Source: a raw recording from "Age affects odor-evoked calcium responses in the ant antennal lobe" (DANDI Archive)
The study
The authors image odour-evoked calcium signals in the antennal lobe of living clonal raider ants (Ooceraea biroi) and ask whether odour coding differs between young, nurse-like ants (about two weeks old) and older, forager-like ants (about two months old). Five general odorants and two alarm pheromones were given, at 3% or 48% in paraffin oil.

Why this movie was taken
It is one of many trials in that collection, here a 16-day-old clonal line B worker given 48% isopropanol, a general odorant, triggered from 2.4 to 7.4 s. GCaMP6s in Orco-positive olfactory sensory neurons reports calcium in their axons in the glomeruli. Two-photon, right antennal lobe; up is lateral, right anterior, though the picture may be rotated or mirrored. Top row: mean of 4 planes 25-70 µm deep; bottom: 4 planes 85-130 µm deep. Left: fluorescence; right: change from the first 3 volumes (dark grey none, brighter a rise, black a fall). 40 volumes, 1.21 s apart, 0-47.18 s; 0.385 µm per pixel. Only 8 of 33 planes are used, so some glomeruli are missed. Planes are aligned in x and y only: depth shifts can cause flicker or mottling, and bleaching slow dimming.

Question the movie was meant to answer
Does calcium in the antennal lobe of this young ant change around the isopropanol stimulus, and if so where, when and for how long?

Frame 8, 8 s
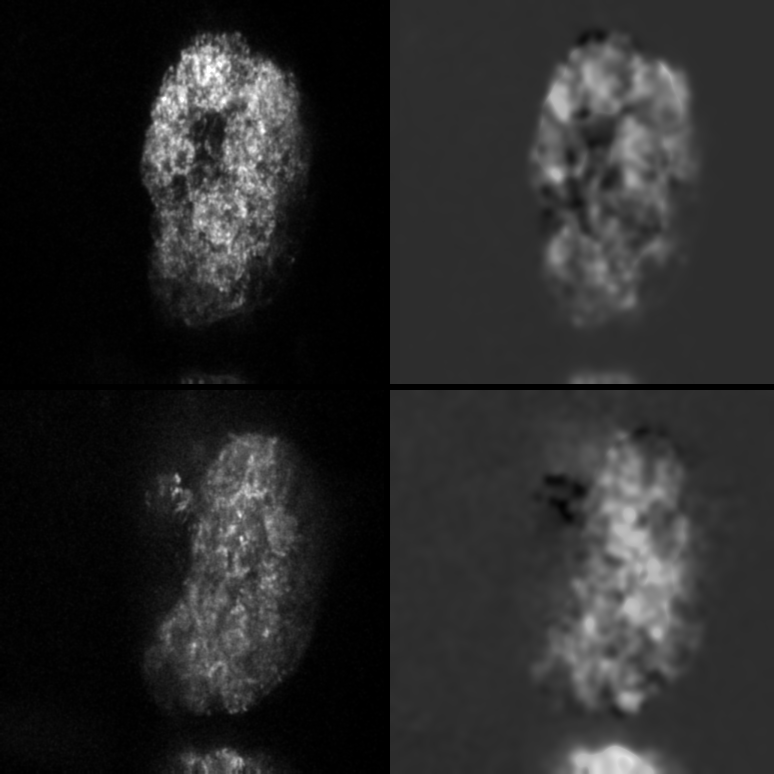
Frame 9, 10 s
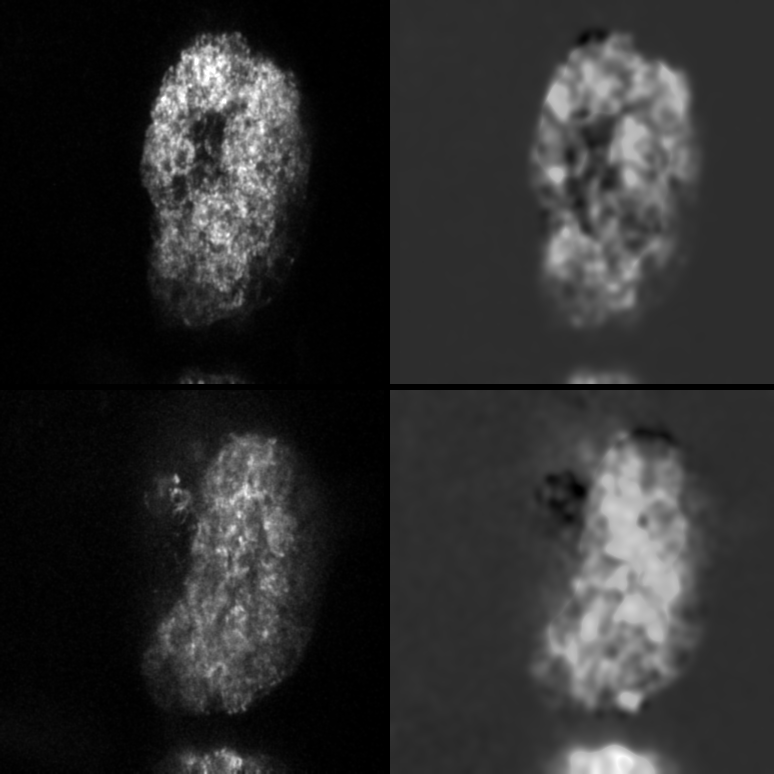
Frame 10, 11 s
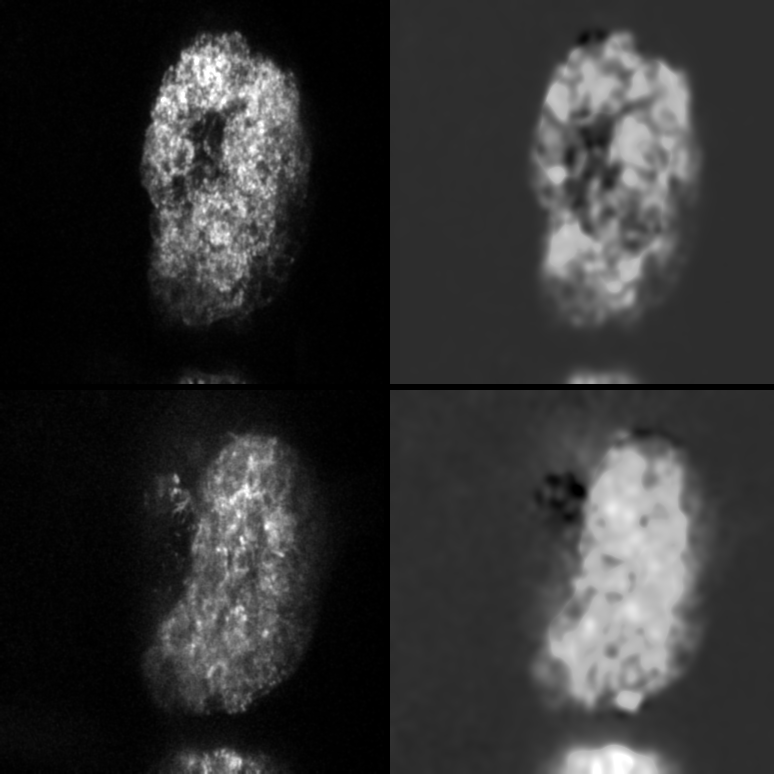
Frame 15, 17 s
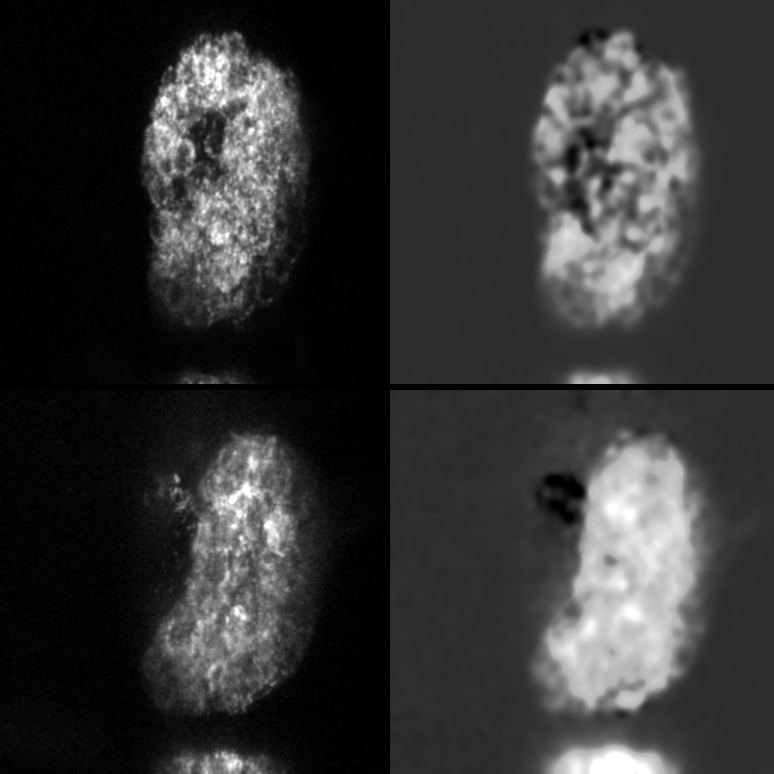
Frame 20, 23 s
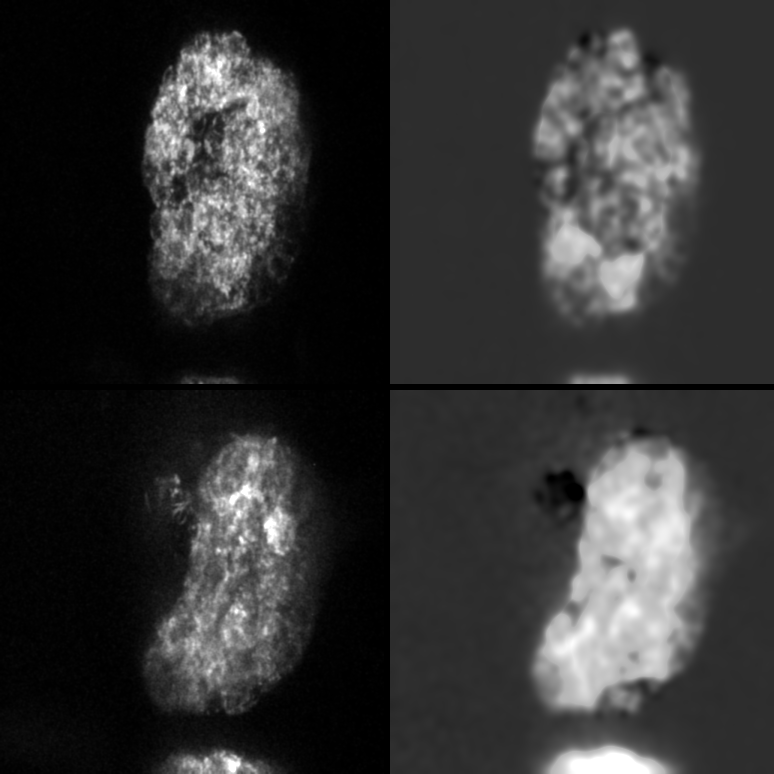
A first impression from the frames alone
Near-uniform gain across the deep lobe instead of a sparse glomerular pattern. Separate rises merge into a column by 10 s and into almost the whole deep lobe by 11-13 s, leaving only small weak islands. Odours usually recruit sparse sets of glomeruli in this species, so lobe-wide gain is unusual. Many receptors may respond to the high concentration. Another possibility is a less specific process in which strong input or the alcohol itself raises calcium in terminals whose receptors do not detect isopropanol. The lack of a matching deep rise in this ant's ethanol trial argues against a generic alcohol or movement effect.

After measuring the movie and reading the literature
Isopropanol lights nearly the whole deep antennal lobe
In all four recordings opened, from three young clonal raider ants, strong isopropanol vapour raised calcium across nearly the whole imaged deep part of the brain's smell centre, as the dataset's own paper already reports; why it is so broad remains untested.

What could not be tested comes first: I had no paraffin-oil, 3% or old-ant movie, no full stack, and no receptor or spike recording. The mechanism is therefore inferred.

What is seen is clear. In four of four trials of 48% isopropanol, from three young ants, at least 92% of pixels in the imaged deep antennal lobe gained over 25% by frame 10. The same share was 3% in one ethanol trial of the main ant and 8% in one ethylpyrazine trial of another ant. In the main movie, 39 of 42 ten-micrometre blocks passed +25%, and 39 of 42 half-rose at frames 9-10. The median then stayed at about +1.1 to frame 20. Participation is near-complete but amplitude varies over fivefold, which the compressed display hides.

Several measurements speak against a tidy story. The brain drifts: fine texture does not return to baseline in the main movie, and a neighbouring tuft dims. Onset in the main movie was 8.5 s, against 4.8-6.05 s in the other three. In the main ant's other trial the breadth faded to 64% by frame 20 and the shallow row barely rose. Drift is still an unlikely main cause, because it occurs without gain in the ethanol and ethylpyrazine movies and continues while gain decays in that same-ant trial. Raw deep planes do not come to resemble the shallow ones. Averaging four planes could fill gaps between responding glomeruli, so 'nearly all pixels' must not be read as 'nearly all glomeruli'.

The simplest reading is that a very strong stimulus recruits many receptor types. Honeybee work shows glomeruli joining as concentration rises. In one ant the shallow medial third responded four times as much as the lateral third, so the gain is not everywhere alike; the main movie lacks that contrast. Spread between neurons remains possible: carpenter ant sensory hairs hold over a hundred neurons, perhaps coupled, and the authors mention this for ageing.

A deep-over-shallow bias, which I first thought worth noting, does not hold firmly: deep absolute gain is clearly larger in two of four trials, equal in one and smaller in the main movie.

The source paper already reports that high-concentration isopropanol frequently gave very broad responses across large portions of the lobe in young but not old ants, too broad to count glomeruli (its Figure S3). The first reader's observation is thus right, its surprise is already answered in print, and its idea of less specific recruitment is untested.

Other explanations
1. Spread between sensory neurons (sensillum coupling or axon terminals) recruits cells whose receptors do not detect isopropanol: about 28%; untested. For: 39 of 42 deep blocks gain; gap-junction coupling is raised by the authors for age effects. Against: low shallow territories, no direct test. 2. Non-specific alcohol or solvent effect: about 8%. For: slow, long rise. Against: one ethanol trial in this ant lacks it; but one trial, and ethanol's vapour dose may differ. The paper's solvent screen speaks against a solvent response, but I could not open such a movie. 3. Depth shift, bleaching or display as main cause: about 4%. For: real drift and incomplete texture recovery. Against: dissociation above, no match to shallow texture and no outline growth, and raw deep fluorescence doubling or more in 3 of 4 trials (325 to 537 in the fourth). 4. Blur from a few bright glomeruli: cannot alone explain it laterally, since outside light falls to about 10% of the interior gain at 5-10 px, 2-4 um, but averaging four planes 15 um apart and axial blur prevent counting glomeruli, and could fill gaps between responders.

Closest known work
Nearest, opened: PMC11265976, same dataset, odour, dose, age and result; what is left as new is only the per-plane description here, which is weak. PMC3474990 (opened, passages): honeybee lobe, more glomeruli join as concentration rises, and saturation by unspecific responses is predicted at very high intensity; other species and odours. PMC6157317 (opened, passages): carpenter ant sensilla hold >100 neurons with putative gap junctions, with simulated current spread; anatomy and model only. PMC2841603 (title and opening only): calcium imaging of general odorants in Camponotus. The authors' earlier whole-lobe study (their reference 18) was not reachable: the id I tried was not in the collection and a title search did not return it.

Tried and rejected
Depth swap of shallow tissue into deep planes (no match to the shallow baseline) and smaller drift as main cause. Lobe outline growth (slightly smaller). Clipping (under 1.5% of pixels at frame 12 in any isopropanol trial). Lateral light spread. Generic alcohol response (one ethanol trial). Deep-over-shallow bias as a firm result: rejected, mixed in absolute units. Literature searches for lateral excitation among insect sensory axons gave no direct match. A first tuft measurement used the wrong coordinates and was replaced. Some frame numbers in the first draft were zero-based indices; a check replaces them.

